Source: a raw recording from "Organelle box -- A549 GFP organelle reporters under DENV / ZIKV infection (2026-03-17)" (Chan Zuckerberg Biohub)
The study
Live human A549 lung adenocarcinoma cells, each well carrying one GFP-tagged organelle marker, were imaged in 3D every 6 h on a spinning-disk confocal in two uninfected wells, one Dengue-infected well and one Zika-infected well.

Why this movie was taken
It is one uninfected control field (well A5), one of 17 control fields with this marker (wells A5 and B5), for comparison with nine Dengue and nine Zika fields. It was not chosen for what it shows and may be uneventful. Left: GFP-tagged G3BP1, listed as a stress granule marker, as a maximum projection that may not span the whole cell depth; gamma 0.7, fixed contrast, brightest parts can saturate. Right: label-free phase, one plane, reconstructed from brightfield. No virus was added to this well. There are only 5 frames, at 0, 6, 12, 18 and 24 h after the first; cells can move, divide or detach unseen between them. Scale 0.353 µm per pixel. No correction for bleaching, drift or focus; no nuclear or membrane channel is shown. Fields of one well may overlap and are not independent replicates.

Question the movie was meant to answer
Without virus, how is the G3BP1 signal distributed within cells, and do it, cell shape or cell number change over 24 h?

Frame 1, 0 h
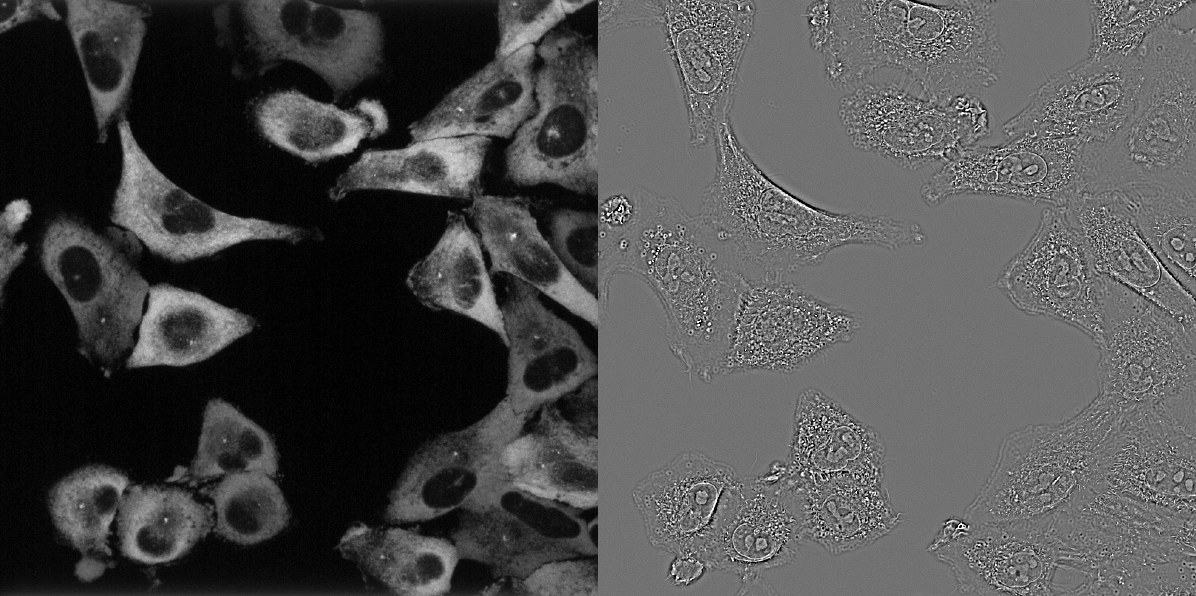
These A549 lung epithelial cells are at rest, keeping G3BP1 dispersed through the cytoplasm rather than gathered into stress granules. G3BP1 binds RNA. In other work, when stress stalls translation initiation and ribosomes run off their mRNAs, the exposed RNA lets G3BP1 cross-link it into condensates, which usually dissolve on recovery. Dengue and Zika can trigger or suppress this response, so this virus-free well sets the baseline for G3BP1 distribution, cell shape and cell number.

Here the marker fills the cytoplasm out to the tips of tapered processes, while the nuclei largely exclude it, standing out as dark ovals or lobes; phase shows nucleoli inside many of them. The softer nuclear edge in some cells probably reflects cytoplasm above or below the nucleus, added by the projection. Neighbours differ clearly in brightness, from differences in expression, cell thickness or both. Several cells carry one or a few small bright puncta, often near or over the nucleus. These are too sparse to suggest a full stress response, and could be small G3BP1 assemblies or autofluorescent vesicles.

The cells are subconfluent, mostly spread and polygonal or spindle-shaped, with open substrate to move into. A few bear rounded protrusions or lie beside small rounded bodies, possibly blebs or debris from dying cells.

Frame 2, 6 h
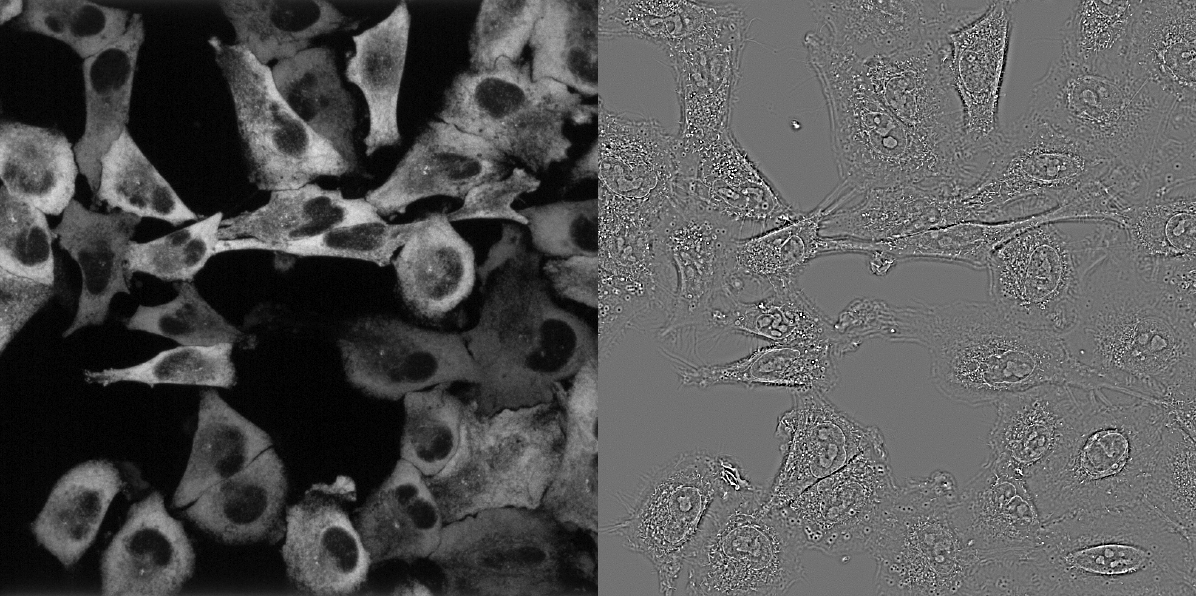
The cells have crawled and reshaped substantially while keeping G3BP1 dispersed in the cytoplasm, so this rearrangement happens without a visible stress granule response. Fine puncta remain few and scattered, nuclei still mostly exclude the marker, and neighbours still differ in brightness.

Cells now bridge the formerly open centre, some drawn out into long thin processes. One bright spindle-shaped cell has a frayed, tapering end that resembles a retracting tail, as expected when adhesions release behind a moving cell. Actin-driven protrusion and myosin contraction probably power this remodelling, though neither is labelled. Toward the bottom of the field, two neighbours, apparently the pair already touching at 0 h, have roughly doubled their contact into a straight border about 40 µm long, consistent with closer adhesion.

The field now holds about half as many cells again as at 0 h. Division alone could do that only if half the cells divided within six hours, so immigration probably accounts for much of the increase, though a stage shift is not excluded. No clear mitosis is caught, and six hours is long enough to miss one. The crowding does suggest a motile, largely viable population.

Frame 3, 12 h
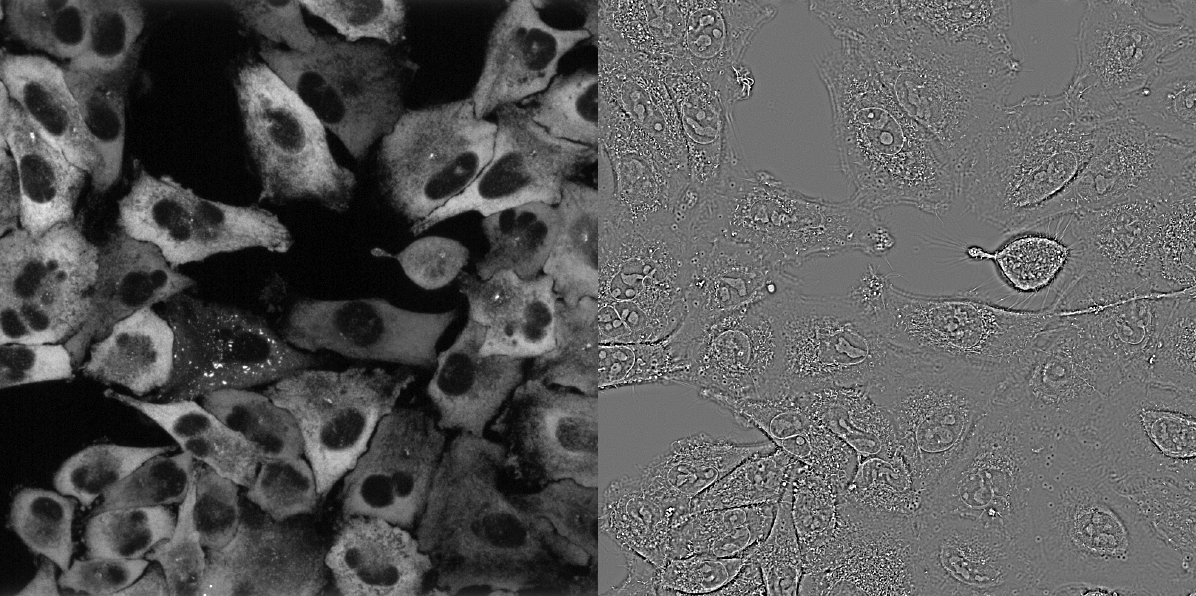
One cell now departs from the dispersed baseline, holding about 50 bright, uneven puncta, most near 1 µm across, crowded around its nucleus while the rest of its cytoplasm is dim. It could be a spontaneous stress granule response, with G3BP1 condensing out of the soluble pool. But the puncta hold only about a fifth to a quarter of its signal, and even with them included the cell averages about half the brightness of the cells in this field, so condensation alone does not explain the dimness and it is probably a low expresser or thin. Autofluorescent lysosomes or GFP-containing aggregates therefore remain possible; without a second marker these cannot be separated. The cell remains spread with an intact nucleus, and its neighbours stay largely diffuse, arguing against a well-wide stress.

Cells have also packed more closely, especially in the lower left, where small cells now abut, while the earlier central bridge has come apart. Migration and probably division both contribute. One cell has rounded up, trailing a stalk and leaving fine retraction fibres in phase. Its marker shows no clear dark nucleus, which fits nuclear envelope breakdown in mitosis, but thick cytoplasm projected over a nucleus, or a detaching cell, would look similar. No chromosomes are resolved.

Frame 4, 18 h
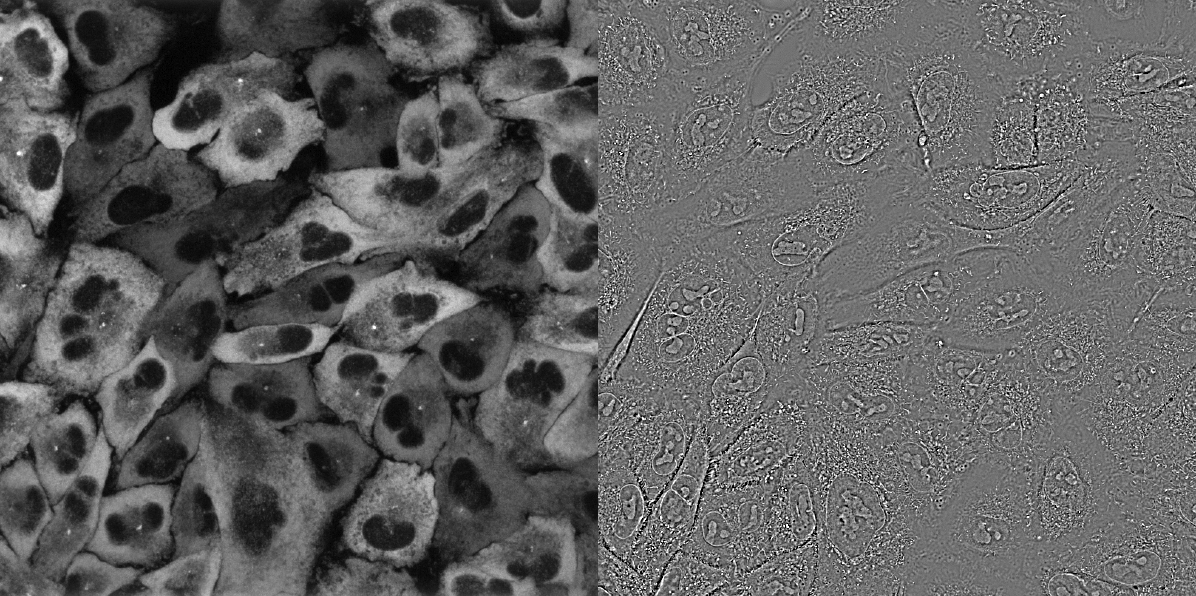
The cells have nearly closed the open substrate, turning a loose, motile population into a near-confluent sheet while most keep G3BP1 diffuse. Neighbours now abut across the former central gap, and their borders fit around each other as polygons or spindles. More cells occupy the field, probably through both migration and division. The rounded cell is no longer present; two small cells sharing a straight border lie about 50 µm from its former position and could be its daughters, but that is a few cell widths away, the lineage is unseen, and it may have respread or detached.

One large cell can be recognised across the gap. It carries three nuclei, one lobed and budded and two oval, with outlines and nucleoli visible in phase, and matches a cell at the field's edge at 12 h. It has crept about 20 µm without rounding in either frame, so part of the population is stably multinucleate.

No cell now shows the dense puncta seen at 12 h. That cell may have dissolved its condensates, moved away or been lost; a dim, diffuse cell nearby cannot be matched to it confidently. Crowding has therefore not produced a widespread stress granule response. Many cells retain one or two juxtanuclear spots, some within a paler zone beside the nucleus, where crowded organelles such as the Golgi or lysosomes probably displace cytosolic G3BP1.

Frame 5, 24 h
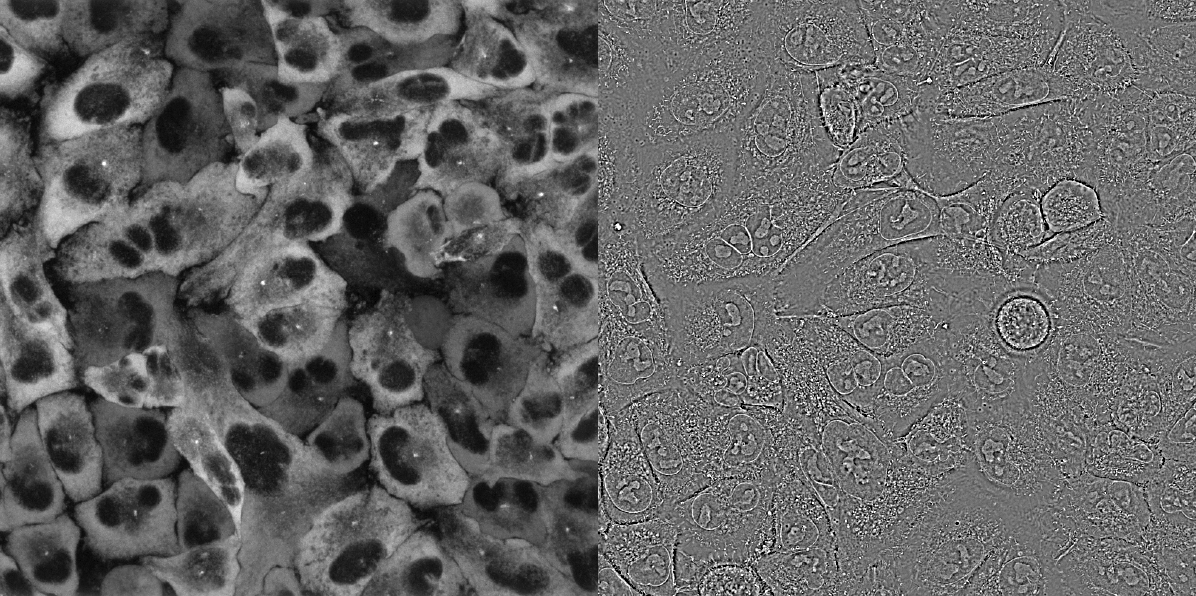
The cells have completed a crowded, near-continuous sheet while keeping G3BP1 mostly diffuse, so a day of migration and rising density brings no widespread stress granule response. Most nuclei still exclude the marker, and many cells keep only one or two juxtanuclear spots. One binucleate cell recognisable from 18 h holds a single spot between its nuclei in both frames, which suits a lasting deposit or organelle better than a brief granule.

One cell right of centre has rounded into a sharp sphere in phase, and its G3BP1 is dim and even with no dark nucleus. This fits mitosis, when cells round up and the nuclear barrier breaks down, better than the stalked cell at 12 h did, though no chromosomes are resolved. A second rounded cell, cut by the bottom edge, looks alike. Just above the sphere, two rounded cells press together; they could be recent daughters or detaching cells.

A few small, bright cells look irregular, with several dark holes or mottled cytoplasm. In the clearest, phase outlines around some holes contain nucleoli, favouring multiple or lobed nuclei over vacuoles alone; damage is still possible. The trinucleate cell has moved about 35 µm since 18 h and a cell with one giant lobed nucleus about 23 µm, while the binucleate cell beside the latter has barely shifted, so cells still migrate within the sheet and the stage alone did not move them.

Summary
These A549 cells kept G3BP1 mostly dispersed in the cytoplasm while they grew from scattered cells into a near-continuous sheet. In other work, G3BP1 condenses with RNA released from stalled translation, so a diffuse pool suggests no widespread stress granule response. At 0 h the cells were spread or spindle-shaped around open substrate, with nuclei largely excluding the marker. By 6 h they had bridged the gap with long processes. At 12 h the bridge had come apart, one cell held many bright perinuclear puncta, and another had rounded on a stalk. By 18 h neighbours abutted across most of the field and no comparable punctate cell remained. At 24 h packing was tighter, one cell was a smooth sphere without a dark nucleus and another looked alike at the field's edge, both probably mitotic, and a few small bright cells looked irregular. Migration and division probably built the sheet together; a few distinctive cells could be matched across the later gaps and had moved, but no division was followed.

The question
The movie answers this partly. G3BP1 distribution is clear: diffuse, mostly excluded from nuclei, with a few small spots in many cells in every frame. The dense puncta at 12 h are the main exception. Cell number in the field clearly rises, from about 25 to about 65 counted by eye with edge cells. That exceeds one division per cell, so immigration or stage drift probably adds to division, but their shares cannot be separated. Open substrate falls from about a third of the field to almost none. Shape shifts from isolated, tapered cells at 0 and 6 h to closely fitted polygons and spindles at 18 and 24 h. Subtle intensity changes remain unresolved, because expression, thickness, projection, focus and bleaching could all contribute. One field cannot represent the well, and brief granules could be missed.

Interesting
1. One cell carried about 50 perinuclear puncta at 12 h while its neighbours stayed diffuse. None of three other control fields showed a cell this densely punctate, whereas puncta that look similar become common by 18 to 24 h in a Zika field and appear in some cells of a Dengue field. Spontaneous stress granules are therefore plausible, but autofluorescent lysosomes or GFP aggregates in a dim cell are not excluded; I am sure of the pattern, not its identity. Imaging every few minutes, cycloheximide to dissolve granules, and TIA1 or LAMP1 staining would separate these.

2. Several cells have lobed or multiple nuclear profiles. One trinucleate cell is recognisable at 12, 18 and 24 h, and phase gives its nuclei their own outlines and nucleoli, so I am fairly confident they are at least largely separate; in other cells lobed single nuclei are as likely. Failed cytokinesis, fusion or nuclear deformation could explain them. A DNA dye, a membrane marker and lineage tracking would test this, with parental A549 cells as a comparison.

3. Many cells keep one or two bright spots near the nucleus throughout, and one binucleate cell kept its spot from 18 to 24 h. They could be small G3BP1 assemblies, aggresome-like deposits near the centrosome, or autofluorescence. I am confident they recur, but unsure they contain G3BP1. Untagged cells, pericentrin and endogenous G3BP1 staining, and photobleaching recovery would help.

